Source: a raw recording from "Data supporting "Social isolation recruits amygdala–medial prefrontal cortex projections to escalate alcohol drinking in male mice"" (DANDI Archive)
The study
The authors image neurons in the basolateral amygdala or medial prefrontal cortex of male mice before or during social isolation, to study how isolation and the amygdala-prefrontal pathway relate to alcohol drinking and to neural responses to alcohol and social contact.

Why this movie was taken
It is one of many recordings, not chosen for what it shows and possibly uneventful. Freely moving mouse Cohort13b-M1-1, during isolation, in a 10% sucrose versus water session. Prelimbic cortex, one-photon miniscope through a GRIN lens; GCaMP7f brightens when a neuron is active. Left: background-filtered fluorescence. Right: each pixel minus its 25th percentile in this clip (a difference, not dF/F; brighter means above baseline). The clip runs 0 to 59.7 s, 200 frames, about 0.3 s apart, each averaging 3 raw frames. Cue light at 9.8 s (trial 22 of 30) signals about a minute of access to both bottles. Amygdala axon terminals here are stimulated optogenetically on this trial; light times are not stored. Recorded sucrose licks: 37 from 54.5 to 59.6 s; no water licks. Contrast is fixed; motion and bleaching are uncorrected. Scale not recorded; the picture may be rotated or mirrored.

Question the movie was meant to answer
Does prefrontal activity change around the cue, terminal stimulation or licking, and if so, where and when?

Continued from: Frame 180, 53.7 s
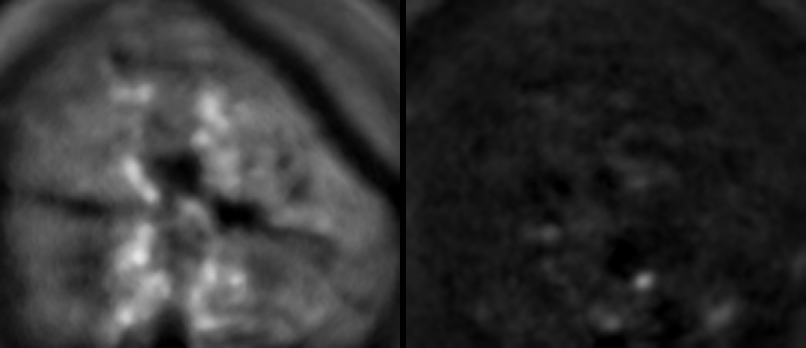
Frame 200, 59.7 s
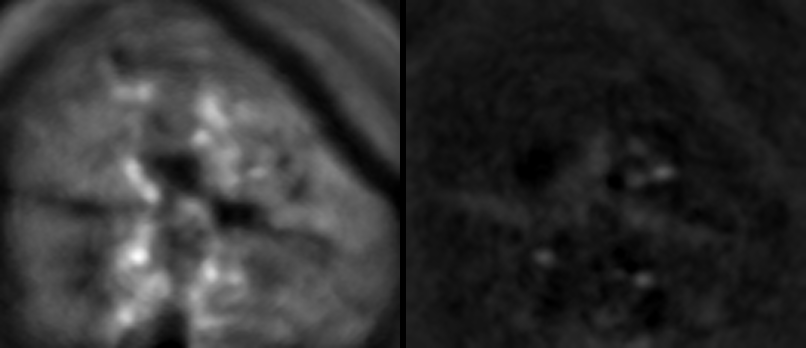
As sucrose licking begins, a few prelimbic neurons become active close together in time, the movie's best candidate for a lick-related response. The outer neighbour of the vessel-junction neuron, which had fired at 49.5 s, begins to brighten in the frame at 54.6 s, just after the first lick, and peaks at 54.9 s; the junction neuron itself stays at baseline. The sustained neuron, already raised, climbs further from 54.3 s and peaks with it, so its extra firing may have begun during approach. By 55.8 s a soma just above the outer neighbour and another across the central vessel are also strongly active. The latter becomes a sharp spot in the filtered image, favouring spiking over movement. In rats, licking changes the firing of many prelimbic neurons (PMC3622888), so such a response is plausible.

All four lose calcium gradually through 59.7 s although licking continues to 59.6 s, so firing probably falls after bout onset. A neuron further out above the side branch brightens near 57.9 s and a lower-edge source near 58.2 s. Dimming along one vessel bank beside diffuse brightening over the vessel suggests a local vessel change, not inhibition.

Similar joint onsets occurred before the cue, and these cells had fired earlier without licking. One bout cannot establish a licking effect, and the terminal contribution remains unknown.

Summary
Prelimbic neurons fire sparsely here, in bursts or longer trains; spikes admit calcium, and GCaMP7f reports it with a delay and a tail. Most transients halve in about 2 s, so tails blend tapering spikes with slow calcium clearance. Activity passes among scattered cells, mostly along the central vessel, and many fire repeatedly. Several are already active at 0.0 s. The strongest coordinated rise comes at 8.1 to 8.7 s, before the cue: two neurons across the vessel brighten together while a group above the side branch climbs more slowly. After the 9.8 s cue a soma above the side branch (10.8 s), a lower-edge soma (11.1 s) and an outer neuron (12.3 s) fire in turn, then activity winds down. The vessel-junction neuron, active at 0.0 and 3.3 s, returns by 19.2 s and near 27, 33.6, 44.7 and 46.5 s. Lower neurons take over from about 34 to 44 s. Around the first licks (54.3 to 56.1 s), four neurons rise close together and then fade. Staggered timing suggests cell-specific inputs or excitability, perhaps with occasional shared drive, but connections cannot be seen.

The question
Partly. Activity changes throughout, but this movie does not clearly tie it to any event. For the cue, the largest rise precedes it, and the rate of new transients in the next 5 s (about 1.6 per second) is close to the pre-cue rate (about 1.4), without a sustained field-wide rise. For licking, the outer neighbour of the junction neuron (from 54.6 s), the sustained neuron (climbing again from 54.3 s), the soma above that neighbour and one across the vessel (by 55.8 s) are the best candidates. The sustained neuron's rise may have started during approach, and all fade while licking continues to 59.6 s. Clusters of onsets as large as these also arise when each source's timing is shifted at random. Terminal stimulation cannot be judged without light times. A weak or cell-specific response could be hidden in spontaneous turnover; aligned repeated trials are needed.

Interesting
1. Some sites reactivate. The junction source fires at 0.0, 3.3, 19.2 s and later; the neuron brightest at 0.0 s returns at 20.7 s; a far upper source is active from 6.0 and again from 39 s; a soma across the vessel fires at 9.6, 24.0 and 56.1 s. A few neurons may be repeatedly recruited by ongoing behaviour. Reuse of sites is clear, but single-cell identity is less certain. Motion-corrected source extraction, two-photon imaging and tracked behaviour would test this.

2. Near-synchronous pairs split. The two neurons rising by 8.4 s then differ: one climbs far higher until 9.3 s, while the other dips and fires again at 9.6 s. Afterwards both decay at broadly similar rates, so the longer glow mostly reflects a larger calcium load. Shared input may start firing and cell-specific factors set its amount. Synchrony within 0.3 s is clear, but chance coincidence is not excluded. Faster imaging and paired recordings would help.

3. Activity is stronger and wider in the first 12 s (about 4 to 5% of the tissue clearly above baseline) than after 15 s (about 1%), and new transients fall from about 1.4 to 0.9 per second. Overall brightness drops only about 2%, so bleaching is unlikely to explain it. Prefrontal firing may drop while the animal waits, but confidence in the cause is low. Event rates across all trials, with no-cue, no-light controls, would test it.

